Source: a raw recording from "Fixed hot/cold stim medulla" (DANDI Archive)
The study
The authors image neurons in live larval zebrafish by two-photon microscopy while the water flowing past is warmed and cooled, to ask how neurons of the medulla represent hot and cold. Optical planes through the hindbrain were recorded one after another, each during its own run of the same roughly 18 min temperature sequence.

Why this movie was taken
It is one plane (index 15) of fish 90, 5 days post fertilisation, nac -/-; Elavl3-H2B:GCaMP6s, not chosen for what it shows. The plane was aimed at the medulla; neighbouring regions may be included. The indicator is in neuronal nuclei: each small spot is a nucleus, brighter when its neuron is active. One grey panel, 0-1068 s, 171 frames, each a 6.3 s average, so fast events are blurred; 0.893 µm per pixel. Approximate water temperature: 25 °C at start; 19 by 78 s; 25 by 103 s; 31 by 162 s; 29 by 195 s; 33-34 by 215 s; about 32 from 253 to 320 s; 18-19 from 415 to 498 s; 25 from 543 to 626 s; 32 from 661 to 733 s; 26 by 807 s; 18 from 924 to 971 s; 28-29 from 1006 to 1020 s; 25 by 1051 s; 30 at the end. Fine speckle is photon noise; the focus can drift; motion and bleaching are uncorrected; contrast is fixed; the view may be rotated or mirrored.

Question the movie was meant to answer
Do nuclei in this plane change brightness as the water warms or cools, and if so which, where and when?

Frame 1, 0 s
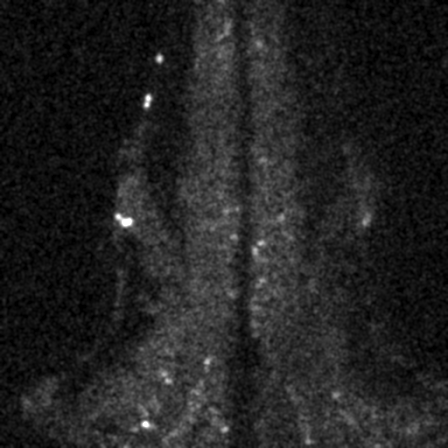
This is the hindbrain of a live zebrafish larva, with neuronal nuclei packed on either side of a dark, nearly cell-free midline. The two columns narrow at one end, probably toward the spinal cord, and flare at the other, probably toward the more anterior brain. The faint clusters flanking them may be cranial sensory ganglia, though one plane cannot settle that.

In other larval zebrafish work, thermosensory endings of trigeminal and other somatosensory neurons detect water temperature and pass it to hindbrain circuits, where some neurons follow heating, others cooling, and others the rate of change. Those circuits help adjust swimming. When a neuron fires, calcium enters and spreads to the nucleus, where H2B:GCaMP6s brightens; the nuclear signal rises and decays over seconds, so it reports sustained activity better than single spikes. The coming cooling and warming will test which nuclei follow temperature.

At 25 °C, before the first cooling, most nuclei share a low, even baseline. A few stand out beside the midline and in the flared region, and the brightest lie lateral to one column. These could be spontaneously active neurons, but high indicator expression, unhealthy cells or, outside the brain, pigment or skin autofluorescence could look the same; only change over time can separate them.

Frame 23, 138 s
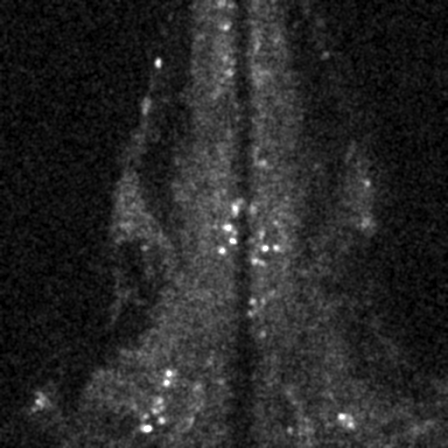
After the water rewarms from 19 to 25 °C, neurons beside the midline become active together on both sides. Through the cooling only a few nuclei there were bright, one staying lit throughout; recruitment begins at about 113 s, while the water holds at 24 to 25 °C, and by 138 s a compact group lies on each side, with a more lateral cluster in the flared region. Because this precedes the climb toward 31 °C, it fits a delayed response to rewarming or swim-related circuits engaged by it, but one warming cannot separate these from spontaneous activity.

An earlier, briefer response appears in the flanking cluster on the side of the outermost spot. Three nuclei there come on at 107 to 113 s, as the rewarming ends, and are off by 132 s. Sensory neurons signalling the rewarming itself could do this. The brightest pair in that cluster persists through cooling, then gives way to a broader patch at 107 s, so focus drift may contribute to its change.

The response is not a general rise: surrounding nuclei keep their even baseline. Some flared-region nuclei flash at 25 to 57 s and quieten near the cold trough, while oblique rows are bright at 113 s and fade by 138 s. The isolated outermost spot stays bright throughout, so it reports little about temperature.

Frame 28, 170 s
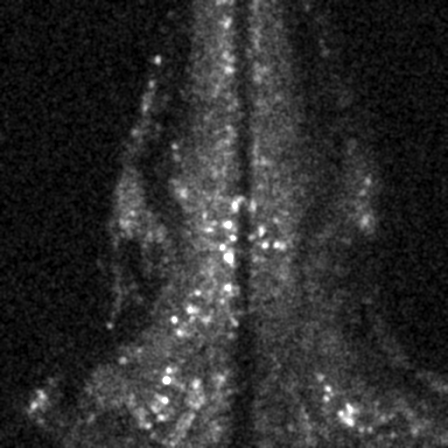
As the water reaches and passes its 31 °C peak, activity rises far more on one side of the hindbrain. Small nuclei beside the midline of the opposite column, lit at 138 s, fade by 144 to 151 s; from 151 s their counterparts come on in the column next to the isolated lateral spot. By 163 to 170 s a band of bright nuclei runs from this column's midline into its flared region. By 170 s, however, the opposite column is brightening again and a compact cluster in its flared region has come up too, so this is an unequal rise on both sides rather than a handover.

Water warms both sides alike. Turning-related circuits, which in other larval zebrafish alternate between sides (PMC4841782), could supply the bias, but the best known of them lies in the anterior hindbrain, probably ahead of these cells. The lateral strand and flanking clusters already differed between sides at the start, so a tilted plane that samples the two sides unequally is at least as likely.

The flanking clusters brighten on both sides at 151 to 157 s and then fade, perhaps a brief sensory response to heating. By 170 s the lateral spot dims as new spots appear along its strand, so a small focus shift may contribute to the last increase, but not to the earlier recruitment.

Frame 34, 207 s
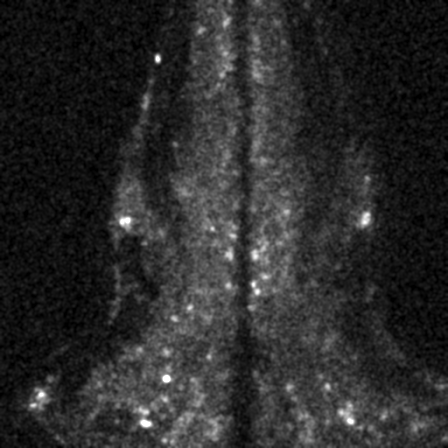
The one-sided activity outlasts the brief dip from 31 to 29 °C, then collapses as the water reheats. In the active column, the oblique group running into the flared region goes first, mostly fading by 182 s, while the nuclei beside the midline stay bright until 195 to 201 s. By 207 s they have lost more than half their signal, whereas nuclei across the midline brighten only modestly. This is mainly a loss on one side, so it adds little to the turning-circuit reading, and one coincidence cannot show that reheating caused it.

The compact flared-region cluster on the opposite side follows its own course: it keeps rising to a peak at 182 to 188 s, after the first warm peak, and declines as the water reheats. A slow, adapting response to the earlier warming would fit.

The flanking cells flicker on both sides together: bright at 176 to 182 s while the water cools, subdued around 188 to 195 s, and bright again at 201 to 207 s as it warms. Their shared timing suggests real common input, but it is not tied to heating alone; water-flow or swim-related input could also reach them. The lateral spot also returns as its strand dims, so a focus shift may add to the last increase.

One flared-region nucleus on the lateral-spot side stays bright throughout.

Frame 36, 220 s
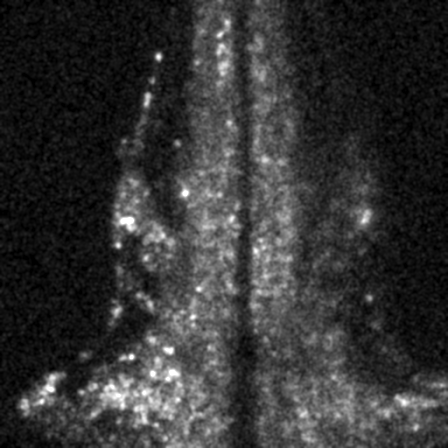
At the 33-34 °C peak the hindbrain moves through the imaging plane. By 220 s a rounded cell group appears medial to the flanking cluster on the side with the isolated lateral spot, the outermost cluster becomes an elongated band, and dense nuclei fill the flared region beside them. These changes bring different cells into view, so the large jump there cannot be read as firing alone, though strong recruitment may be superimposed. A neighbouring plane of this fish, recorded in its own run, makes the same change at nearly the same point of the temperature sequence. That favours displacement driven by the heating, through the preparation or through a struggle evoked every time, over a chance movement.

Before the main shift, at 214 s, the opposite paramedian nuclei fade a little and scattered nuclei come on where the lateral-spot column begins to flare. By 220 s both narrow columns are brighter, so the side-to-side swing lasts only one frame. Alternating circuits engaged by noxious heat could do this, but the outermost cluster was already lengthening at 214 s, so the first cell replacement could too.

The flanking cells stay bright on both sides, with only a modest dip opposite the lateral spot, which still fits warmth input. The persistently bright flared-region nucleus dims slightly at 214 s and recovers by 220 s.

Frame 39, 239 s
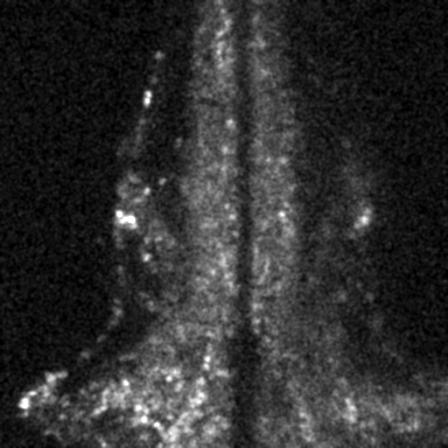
With the water just past its 33-34 °C peak and cooling only slightly, activity in the flared region stays one-sided. Bright nuclei still crowd the side with the isolated lateral spot, but the active set changes: several nuclei along its lateral margin dim, a small group nearer the midline lights up at 226 s, and by 239 s an oblique row there is bright. The opposite column briefly brightens at 226 to 232 s, then fades.

The same side of the flared region has been the brighter one in every frame so far, at 25 °C as well as in heat. A tilted plane, cutting denser cells on that side, explains such a constant bias more simply than a turning-related state. A lasting response to heat may add to it.

The elongated outermost band persists, so the tissue shift at 220 s was a lasting change of plane rather than a passing jerk. Continuing small shifts may explain part of the turnover.

The flanking nuclei stay bright on both sides to 239 s. Sensory neurons that signal warmth itself, not just heating rate, would do this. The rounded group beside them dims, leaving a single bright nucleus.

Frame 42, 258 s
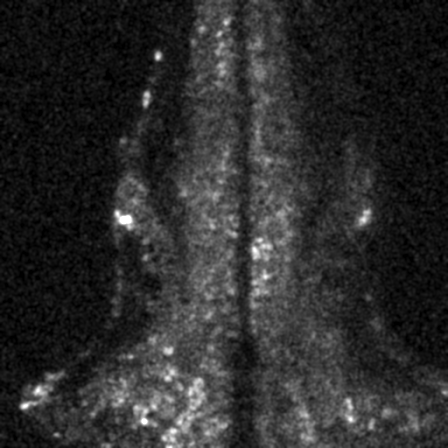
Paramedian neurons keep fluctuating while the water settles near 32 °C, so heating is not needed for each change. Opposite the isolated lateral spot, a paramedian group comes on at 245 s, dims at 251 s as nuclei across the midline brighten modestly, then returns more strongly by 258 s. Turning circuits in other larvae alternate spontaneously and switch faster in warmer water (PMC10171858), but in that work the switching rate rises from about 0.1 to 0.6 per second between 18 and 33 °C. At 32 °C most such switches would be blurred within one frame here, so these slower changes are a poor match. Two or three swaps are also too few to tell alternation from independent fluctuation.

The flared region does not follow these changes: its oblique row stays bright throughout on the lateral-spot side, and a nucleus at that region's margin comes on at 245 s and persists. Lasting warmth-driven activity or the changed plane are good candidates. On the same side, a few cells between midline and flare light up at 245 s, as they did at 226 s, too briefly to interpret.

The flanking cells stay bright on the lateral-spot side, while their counterparts dip at 251 s and partly recover. That still suits warmth-signalling sensory neurons.

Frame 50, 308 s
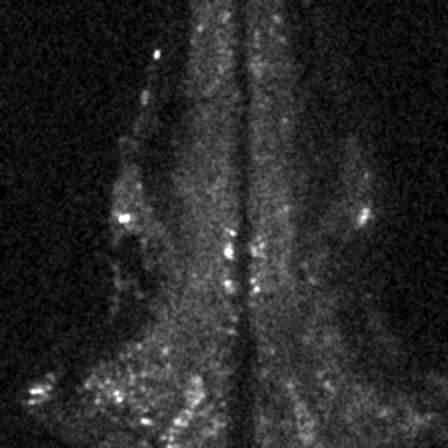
With the water held near 32 °C, paramedian neurons on both sides become active together. The group opposite the isolated lateral spot was already lit at 258 s; its counterparts across the midline join at 264 s, form two bright clusters by 283 s, and both sides remain active to 308 s despite small fluctuations. This weakens a strictly alternating turning circuit. Shared warmth-driven input or bilateral swim drive could produce it, but without tail recordings neither is established.

Meanwhile the tissue slides back through the plane under steady warmth: the outermost band shortens, the isolated lateral spot regains its brightness over its neighbouring bead, and the hindbrain has moved about 4 µm along its length since the start. The heat-linked displacement therefore relaxes before any cooling. The narrow columns become more even and many flared-region nuclei dim over the same period, so adaptation after heating cannot be separated from crowded cells leaving the plane. One medial flared-region nucleus flashes at 270 to 276 s and again at 295 s, too briefly to follow temperature.

The flanking cells stay bright on both sides with modest dips, still consistent with sustained warmth signalling. The oblique row has a fainter mirror counterpart; high indicator expression may contribute to its steady brightness.

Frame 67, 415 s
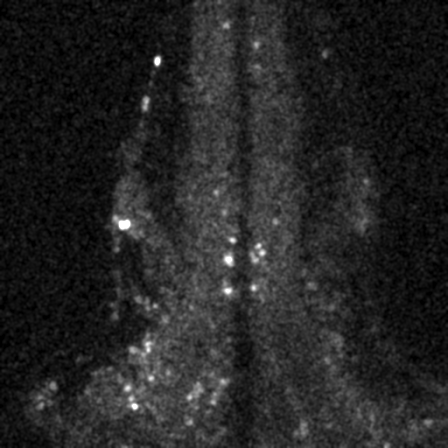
Cooling from 32 to 18-19 °C does not switch off the paramedian neurons: the groups on both sides stay bright throughout, losing only a nucleus or so opposite the isolated lateral spot. Warmth therefore cannot be what sustains them, contrary to one option I gave at 308 s. A persistent arousal or motor-related state, or slow tonic firing, fits better; in other larvae, caudal hindbrain neurons that hold eye position also fire persistently (PMC6936144).

The flared region first quietens, with its oblique row fading by 364 s. From 377 s, well into the cooling, separate nuclei brighten on the lateral-spot side, and by 402 to 415 s a further cluster has joined along its lateral margin. These are candidates for cooling-driven neurons, and the same side of a separately recorded neighbouring plane brightens at the same stage. However, the hindbrain slides back about 4 µm during this cooling, so both runs may be bringing in the same new cells, and the opposite side shows little matching recruitment.

The flanking cells now disagree: those opposite the lateral spot dim progressively, as warmth sensors should, but the bright pair on its side has not yet dimmed as the water reaches 19 °C. A single warmth-following response does not describe both.

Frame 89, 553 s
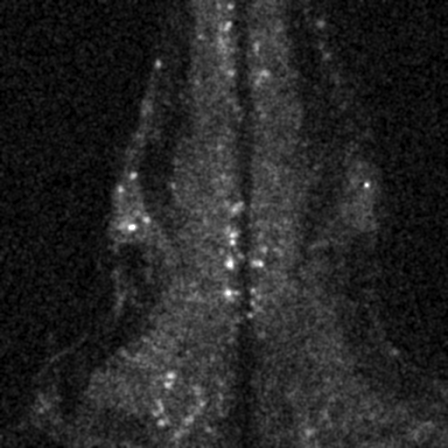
Sustained cold quietens this hindbrain plane, and rewarming reactivates it. With the water still at 18-19 °C, the lateral-margin cluster in the flared region is lost by 440 s, leaving one bright nucleus that fades by 509 s. Those cells are therefore poor candidates for signalling cold itself; a transient response to cooling, a movement bout or drift fits better. Paramedian neurons also drop out gradually, though a facing pair across the midline stays lit, probably tonically active.

The flanking cluster responds early in rewarming. The same three nuclei that lit at 107 to 126 s come on again from about 528 to 534 s, as the water passes 23 °C, and are still lit at 553 s. Because they repeat in the same arrangement, they are good candidates for neurons driven by rewarming from cold. Neighbouring cells in that cluster were already bright before they appeared, so a change of plane alone does not explain them.

Paramedian neurons return on both sides by 528 s, and by 553 s many more are active, extending into the narrow columns as a new set lights up in the flared region. This resembles the recruitment at 138 s, although a small plane shift may add cells.

The bright flanking pair dims sharply by 440 to 459 s. A broader patch returns there from 484 s, before rewarming, so temperature alone does not explain it.

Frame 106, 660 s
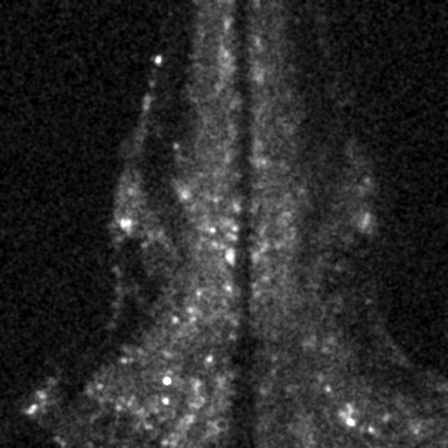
Reheating again recruits neurons predominantly on the side with the isolated lateral spot. At a steady 25 °C, activity first grows and then wanes: by 572 to 584 s more paramedian neurons and a row in the flared region are active on both sides, and by 622 s many have faded. Constant temperature cannot explain that rise and fall directly, but a delayed, adapting response to rewarming could. A separately recorded neighbouring plane follows the same course in both flared regions, which argues against purely spontaneous activity.

As the water climbs to 32 °C, an oblique group linking the midline to the flared region comes on from 641 s and is clear by 660 s, with many flared-region nuclei, while a smaller cluster returns opposite. This resembles the pattern near 31 °C at 163 to 170 s, so heating now looks likelier to drive some of these cells, although the paramedian nuclei shift slightly and drift may add others. The three early-rewarming nuclei of the flanking cluster are off by 578 s; only one of them flashes briefly during this climb, so they seem tied to rewarming out of cold.

The bright flanking cells are lit on both sides at 591 s, dim by 609 s and bright again by 622 s, all before heating starts at 626 s, so heating alone does not explain them.

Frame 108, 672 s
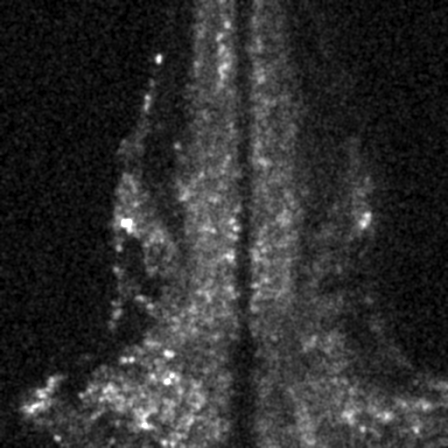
As the water reaches 32 °C, the hindbrain appears to move through the imaging plane, much as it did at the 220 s heat peak. Over two frames the rounded cell group medial to the flanking cluster reappears on the lateral-spot side, the outermost cluster lengthens into a band, and new beads emerge along the lateral strand. Dense nuclei then fill the flared region beside them. A similar change at two heating peaks suggests heat-linked displacement, perhaps from heat-evoked struggling or from expansion of the preparation. My suggestion at 220 s of strong recruitment there is therefore weaker.

The brightest paramedian nucleus fades by 666 s. The oblique group is still strong in that frame, with its brightest cells slightly changed, and is largely lost at 672 s as the plane moves. Its disappearance therefore cannot be read as the end of a response. A paramedian row in the narrow column brightens at 666 s.

The flanking cells brighten on both sides by 666 s and stay bright. Their recognisable positions make heat-driven sensory activity plausible, but focus could contribute.

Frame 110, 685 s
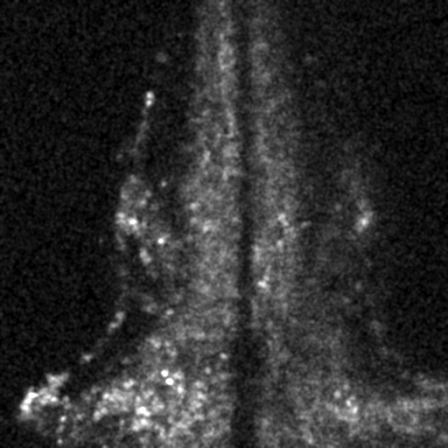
The hindbrain keeps moving through the imaging plane even though the water holds near 32 °C, so this is not one brief jerk. The isolated lateral spot dims while the next bead along its strand brightens, new beads appear towards the outermost cluster, and that cluster broadens. Such a sequence fits a slanted strand of cells sliding through the plane. Slow, delayed thermal expansion now looks somewhat likelier than a single struggle, though repeated movements remain possible.

Neuronal changes are therefore hard to separate from cell replacement. The paramedian nuclei and narrow-column row on the lateral-spot side fade by 685 s as a few nuclei brighten opposite; this resembles earlier handovers, but cannot be credited to firing. The bright flared-region pair changes orientation, so it may not be the same two cells throughout.

The flanking cells remain bright on both sides, fading modestly, compatible with continued warmth input plus adaptation or drift.

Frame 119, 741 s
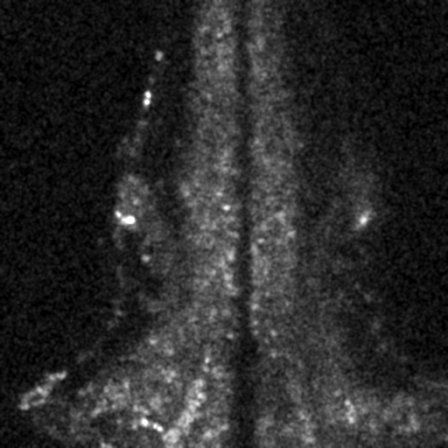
The hindbrain begins to slide back through the imaging plane. Under steady 32 °C the return is slow and partial: between 704 and 735 s the rounded group beside the flanking cluster fades and the outermost band shortens slightly, but the isolated lateral spot only half recovers and fluctuates. The return quickens by 741 s, as cooling starts. A displacement that follows the bath with a lag and relaxes under steady warmth, as after the first heat peak, fits slow thermal equilibration of the preparation. A neighbouring plane of this fish, recorded in a separate run, is displaced along the hindbrain in nearly the same way over the whole sequence. That makes a chance struggle an unlikely cause, though heat-evoked movement in every run is not excluded.

The crowded flared-region nuclei on that side dim with this return, so lost activity cannot be separated from cells leaving the plane. An oblique row emerges there by 741 s, as one did after the first heat peak; delayed warmth-related activity or the same plane being revisited could explain both.

Paramedian activity stays weak on both sides, a little stronger on the lateral-spot side by 741 s, with no clear handover.

The flanking cells stay bright on both sides while their surroundings fade, which makes sustained warmth input somewhat more plausible; the coming cooling will test it.

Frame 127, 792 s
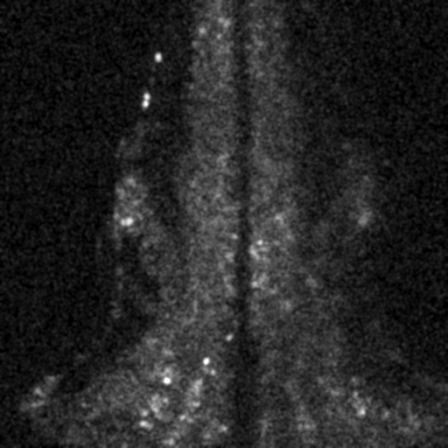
As the water cools from 32 toward 26 °C, paramedian neurons become active in brief, unequal turns on the two sides. A compact group opposite the isolated lateral spot comes on at 748 s and fades by 754 s as nuclei across the midline brighten to a peak at 760 s. Both sides are active at 766 s, the lateral-spot side leads at 773 s, and the opposite group leads modestly by 792 s. Turning-related circuits could do this, and cooling itself moves only one way, but so few exchanges do not separate alternation from independent flickering.

The plane is also moving. The tissue slides most of the way back by 760 s, then shifts out again at 773 to 785 s, when the outermost cluster lengthens and the lateral spot dims, and returns by 792 s. The early exchange from 748 to 760 s runs during the first slide and the later one overlaps the second shift, so changing cells may contribute to both.

In the flared region on the lateral-spot side, one medial nucleus is bright at 748 s, fades, and returns at 785 to 792 s, roughly in step with the opposite paramedian group, so it may belong to the same network. A nearby pair, bright at 760 to 766 s, follows neither side consistently.

The flanking cells dip at 760 s, recover, then dim on both sides by 792 s, which suits falling warmth input but also falls within these shifts.

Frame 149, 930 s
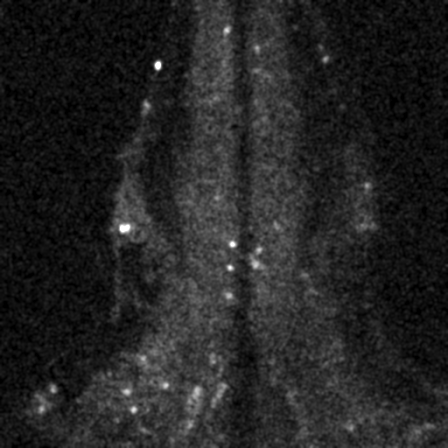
Cooling from about 27 to 18 °C silences much of the hindbrain but leaves a sparse set of paramedian neurons active. The flared region loses most of its bright nuclei by 836 s and is nearly quiet at 861 s. Meanwhile three discrete nuclei in a row beside the midline, on the lateral-spot side, strengthen to a peak around 886 s and are still bright at 930 s; a reduced group persists opposite. The earlier coolings also left only a few paramedian nuclei lit, so this looks like a repeatable cold state: tonic or cooling-driven cells outlasting swim-related ones.

From 886 s, scattered flared-region nuclei and then two oblique rows appear on that side, with fainter mirror rows opposite, much as they did late in the previous cooling. That could be cold recruitment, but the hindbrain slides about 3 µm along its length between 880 and 930 s, and new beads beside the opposite column and a fading strand show cells being exchanged.

The flanking pair on the lateral-spot side dims by 886 s, then recovers to strong brightness at 18 °C, so falling warmth does not explain that pair. The main spot in the opposite flanking cluster stays dim in the cold, as a warmth-following cell should.

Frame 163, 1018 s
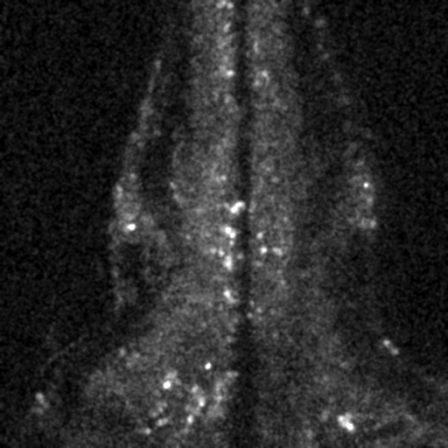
Rapid rewarming from 18 to 28-29 °C reawakens the quiet hindbrain. In the last of the cold only two of the three paramedian nuclei on the lateral-spot side stay lit, continuing through 986 s with warming already under way, so they look tonically active rather than cold-driven. The opposite group is nearly gone by 942 s and the flared region mostly fades, so the cold recruitment suggested at 930 s was at best transient.

The flanking cluster on the lateral-spot side leads the response. The same three nuclei that lit during the two earlier rewarmings, at 107 to 126 s and from about 528 s, come on again between 993 and 1005 s and are fading by 1018 s. A third repeat at the same stage makes these the clearest rewarming-driven cells so far, probably ganglion neurons. A few paramedian cells return opposite by 1005 s.

By 1018 s many paramedian neurons are active on both sides, more on the lateral-spot side, with oblique rows in the flared region and a compact cluster opposite. Recruitment has now accompanied each return to warmth, strengthening a link to rewarming or the swim drive it evokes. Flanking cells leading central ones would suit sensory input, but the lateral spot fades away meanwhile, so tissue displacement adds to the later changes.

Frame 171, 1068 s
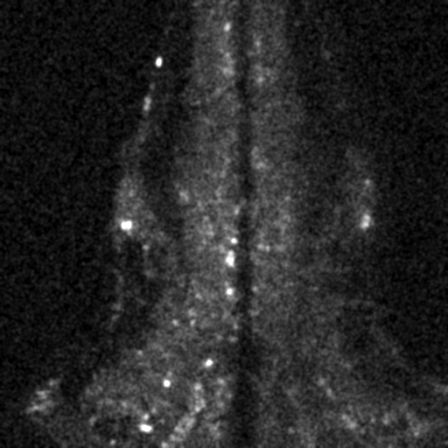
After the rewarming to 28-29 °C, an oblique group of neurons linking the midline to the flared region fires transiently on the lateral-spot side. It appears at 1024 s, peaks around 1030 s as the water starts to cool, and is mostly gone by 1049 s near 25 °C. A similar oblique group followed the heatings at about 163 and 660 s, and a neighbouring plane recorded separately shows one at the same stage of the first and last of these. It is one of the better candidates for a delayed, heating-evoked response, perhaps turning-related. The compact flared-region cluster opposite stays bright to 1049 s, then fades; having also followed the two earlier rewarmings, it fits a slow, adapting rewarming response.

During the final reheating to 30 °C, activity drops in both narrow columns and in the opposite paramedian group, so heating does not always recruit these cells. On the lateral-spot side, after a dip at 1049 s, the row of three paramedian nuclei strengthens again. The isolated lateral spot returns as the opposite strand fades, showing that the plane has shifted again, which may explain part of both changes. The flanking cells brighten on both sides by 1068 s, compatible with warmth input, but the shift keeps that unproven.

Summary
The larval hindbrain receives water-temperature signals through somatosensory neurons, and its circuits help adjust swimming; calcium entering active neurons brightens nuclear H2B:GCaMP6s. Here, sparse activity at 25 °C gave way, after the first rewarming from 19 °C, to a brief response in the flanking cluster (107-126 s) and then to paramedian and flared-region recruitment on both sides (113-170 s), stronger on the lateral-spot side. Later rewarmings repeated that order (528-584 and 993-1030 s). Cooling quietened much of the plane but left some paramedian nuclei lit (to 415 s, and again to 930 s).

Many responses did not simply follow temperature: activity waxed and waned at 25 °C (572-622 s), and paramedian activity fluctuated between sides (201-258, 748-792 s) without a demonstrable alternation. Overall the two sides rose and fell together, and no tail movement was recorded. The tissue also moved through the plane, most obviously at 220 and 672-760 s. A neighbouring plane recorded in a separate run moved almost identically, so this displacement is locked to the temperature sequence and some apparent recruitment was cell replacement.

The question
Yes, with limits. Nuclei change brightness with the sequence, and some changes repeat. The clearest are three nuclei in the flanking cluster on the lateral-spot side, lit briefly at each rewarming from cold (107-126, 528-572, 993-1018 s). A compact flared-region cluster on the opposite side rises after each rewarming, decays in sustained warmth and is silent through the first long cold; its time course matches the neighbouring plane (r = 0.93). An oblique group on the lateral-spot side follows heating (157-176, 641-666, 1024-1043 s). The main spot in the flanking cluster opposite the lateral spot follows temperature most closely (r = 0.77, and 0.76 in the neighbouring plane), though it flickers and its counterpart across the midline is also bright at 18 °C. Recruitment late in cooling (377-415, 886-930 s) fades while cold persists, so no cold-signalling cell is established. Because displacement also tracks temperature, single-nucleus assignments remain provisional.

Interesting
1. Three flanking nuclei respond to rewarming out of cold but, apart from one brief flash, not to the further climb from 25 to 32 °C. They may be ganglion neurons tuned to warming from a cold baseline, or to recovery from cold. Moderate to high confidence in the response, low in its cause; repeating the ramp from different baselines with motion correction would test this, and a constant-temperature flow control would exclude lateral-line input.

2. A few paramedian neurons stay lit through both long coolings, and similarly placed nuclei recur at 553 and 1068 s. They could be tonically active neuromodulatory or postural cells, or eye-position neurons, which fire persistently in the caudal hindbrain of other larvae (PMC6936144). Low to moderate confidence; tail and eye tracking with volumetric imaging, then transmitter labelling, would test this.

3. The hindbrain shifts by about 4 µm along its length as well as in depth, lagging the water by roughly a minute. Slow thermal equilibration of the preparation is the simplest explanation; muscle tone or struggling evoked in every run could contribute. High confidence in displacement locked to the sequence, moderate in a thermal cause; a non-calcium nuclear marker, paralysis and a fixed-fish control would separate these.

